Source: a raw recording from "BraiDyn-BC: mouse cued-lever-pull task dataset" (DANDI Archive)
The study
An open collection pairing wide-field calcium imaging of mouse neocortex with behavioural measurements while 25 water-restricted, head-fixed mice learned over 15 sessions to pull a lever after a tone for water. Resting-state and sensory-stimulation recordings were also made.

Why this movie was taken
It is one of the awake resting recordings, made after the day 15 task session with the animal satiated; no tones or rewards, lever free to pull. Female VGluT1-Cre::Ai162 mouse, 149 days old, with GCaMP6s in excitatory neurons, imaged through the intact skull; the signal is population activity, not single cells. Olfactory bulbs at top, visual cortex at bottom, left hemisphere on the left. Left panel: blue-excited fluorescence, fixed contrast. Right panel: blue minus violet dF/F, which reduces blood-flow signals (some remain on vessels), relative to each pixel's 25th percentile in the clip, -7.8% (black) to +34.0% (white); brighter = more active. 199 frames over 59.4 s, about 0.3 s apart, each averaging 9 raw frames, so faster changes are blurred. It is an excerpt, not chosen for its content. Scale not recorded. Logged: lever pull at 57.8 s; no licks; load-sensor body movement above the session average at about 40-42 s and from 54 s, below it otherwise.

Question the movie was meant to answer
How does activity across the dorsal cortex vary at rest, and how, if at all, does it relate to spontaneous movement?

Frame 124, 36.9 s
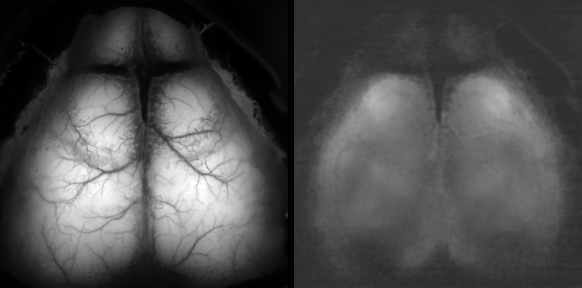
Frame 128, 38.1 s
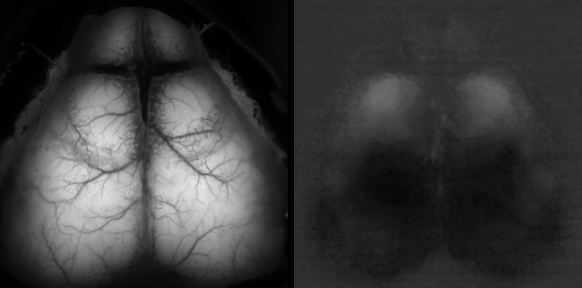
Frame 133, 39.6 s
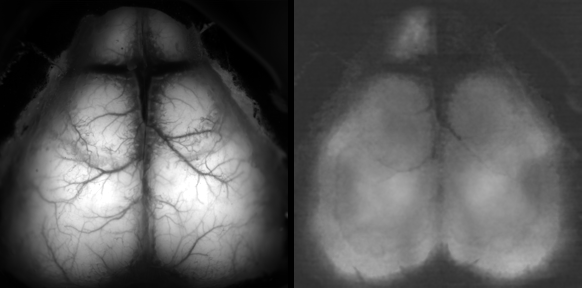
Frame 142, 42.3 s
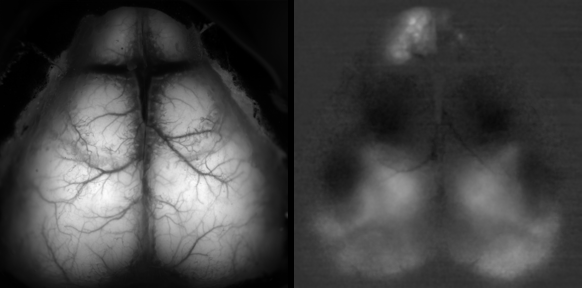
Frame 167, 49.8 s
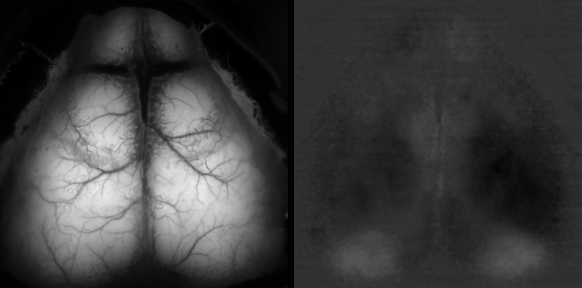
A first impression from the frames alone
Left olfactory bulb is repeatedly recruited almost alone, in clustered spots. Seen: the left bulb lights strongly at 39.6-42.9 s and from 54 s, with only faint right spots, and more weakly near 4.8, 14.4 and 30.0 s. The signal is broken into small clusters. Known: VGluT1-Cre can report mitral and tufted cells, and glomeruli are clustered input units. Inference: sniffing through a mainly open left nostril could explain it. The summary says both bulbs rose together in two other recordings of this mouse, which argues against fixed optical or expression asymmetry.

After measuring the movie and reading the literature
One smell centre active while its twin stays silent
In one minute from one resting mouse, activity in the left olfactory bulb (the brain's first smell centre) rose five times and the right bulb failed to follow all five times, although the two bulbs had moved together in the same mouse 6 and 14 days earlier; the cause was not measured.

The tests that would settle the cause, nasal airflow on each side, a naris block and this mouse's other resting sessions, could not be run. What follows separates what is seen from what is guessed.

Each olfactory bulb is fed mainly by the nostril on its own side (PMC11540595), and in awake mice activity rises bulb-wide with sniff bursts, even in clean air (PMC3610170). Two bulbs on one head should then usually move together. In five comparison movies they do: correlation 0.95-0.99, with the right following in 33 of 35 left events.

In this clip the right follows in 0 of 5. The left rises by 3.3-8.6% while the right changes by -0.7 to +0.4%. Whole-clip correlation is 0.15, no better than shifted data, and 0.10-0.30 across 18 choices of region. The right bulb is not hidden: its brightness relative to the left is 0.76, against 0.77 and 0.74 in earlier sessions. Blue fluorescence alone shows the effect. Averaging and blood-flow correction are the same in every movie, and further averaging leaves the controls coupled. The excerpt is one minute of ten, so duration is unknown.

The left response is ordinary. Its pattern repeats across events and matches the task sessions at r 0.84-0.85. It follows movement, strongly in two episodes and modestly otherwise (r 0.91 overall, 0.51 in quiet bins). So 'left recruited almost alone' is better put as the right failing to follow.

The silence is not total. One right spot still follows the left (slope 0.47 against 0.11 around it), a faint medial patch does too, and small frame-to-frame changes still correlate at 0.58. These count against a complete block.

The best reading, about 0.55, is lost sensory drive on the right from a mostly closed airway. Recent damage on the right (0.15) and one-sided central gating (0.15) remain. Spontaneous bulb firing can survive nerve block in anaesthetised rats (PMC3166066). The comparison sessions of this mouse were task sessions 6 and 14 days earlier, so rest and day are confounded; two other mice at rest stayed bilateral.

In the passages found, the source paper says only that the bulb tracks pupil size. The nearest opened work plugs one nostril for a day and finds lower bulb activity markers (PMC8018761). What is left as new is a spontaneous case filmed live with both bulbs in view, in one mouse and one minute. The rest of this recording, the other rest sessions and the filmed right nostril would show whether it reverses, as a nasal cycle predicts.

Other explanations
1) Right epithelium or bulb damaged or inflamed after day 12 (about 0.15). For: near-total silence; on day 12 a late stretch already had slope 0.50, r 0.85, and one of 8 day-12 left events lacked the right. Against: normal resting brightness. One minute cannot separate it from a blocked nostril.
2) One-sided central gating by feedback or neuromodulation, perhaps state-specific (about 0.15). For: rises go with movement and posterior cortical activity (parietal r 0.67). Against: two other mice at rest stay bilateral (r 0.98, 0.99); parietal cortex is symmetric (r 0.97), though front cortex slope is 0.66. This mouse was seen at rest only here.
3) One-sided odour or air stream (about 0.05). Against: five events tied to movement, with the usual left pattern.
4) Optical, registration or correction artefact (about 0.03). Against: raw blue shows it, brightness ratio unchanged. Such an artefact is real elsewhere: GC#53 has corrected slope 0.41 but blue slope 0.97.
5) Right spot as scattered left light: its surround has slope 0.11 against 0.47, so unlikely for the spot; the faint medial patch could be scatter.
Unknown: about 0.07.

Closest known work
Nearest opened: PMC8018761 (passages): a 24 h plug in one nostril lowers activity markers in mouse bulb neurons; the authors liken it to natural transient blockage. Same: one-sided loss of bulb activity. Differs: imposed block, tissue markers, no live bilateral record. Left as new: a spontaneous, near-complete silence of one bulb filmed beside its active twin.
PMC3610170 (opened, passages): awake mitral/tufted wide-field calcium, bulb-wide rises with sniff bursts in clean air. Differs: left bulb only.
PMC3166066 (opened, passages): cites attenuation after naris closure; finds spontaneous firing survives nerve block in anaesthetised rats. Partly against the airway reading.
PMC5849312 (opened, passages): nasal cycle occurs in several animal species; rat left and right mucosa differ. Nose, not brain.
PMC11540595 (opened, passages): one-nostril odours in awake mice; ipsilateral bulb input. Olfactory cortex, imposed stimuli.
PMC8422849 (opened, passages): each bulb can be used independently; optogenetic.
PMC12307678 (source, opened): bulb tracks pupil.

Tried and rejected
Rejected: saturation, repeated frames, violet or blood-flow origin, loss of right brightness; a generally weak right bulb (slope 0.73-0.78 in two task clips); choice of region (18 variants).
Processing: averaging 9 raw frames cannot create it, since all movies share it and stay at r 0.92-0.99 even after a further tenfold averaging; the left-right split, baseline percentile and blue-minus-violet step are also shared. A delayed right response is not seen: within 3 s either way the largest lag value is r 0.25. Excerpting matters: the clip is 1 of 10 minutes, so how long the silence lasts is unknown.
Measurements against my reading: whole-clip frame-to-frame changes still correlate at 0.58 and high-passed traces at 0.38, slope 0.11, so fast coupling is reduced, not absent; small-region r reaches 0.30; right spot r 0.72 with left; two exceptions of 35 in controls.
Right bulb alone: about +2.1% (left +1.0%) in 23 frames after 35 s; its map correlates 0.67 with plain brightness structure, so it was not taken as neural, but a weak right response is not excluded. Right spot is not special in the task (1.36 vs 1.20; 1.09 vs 1.02). First registration run failed and was redone.

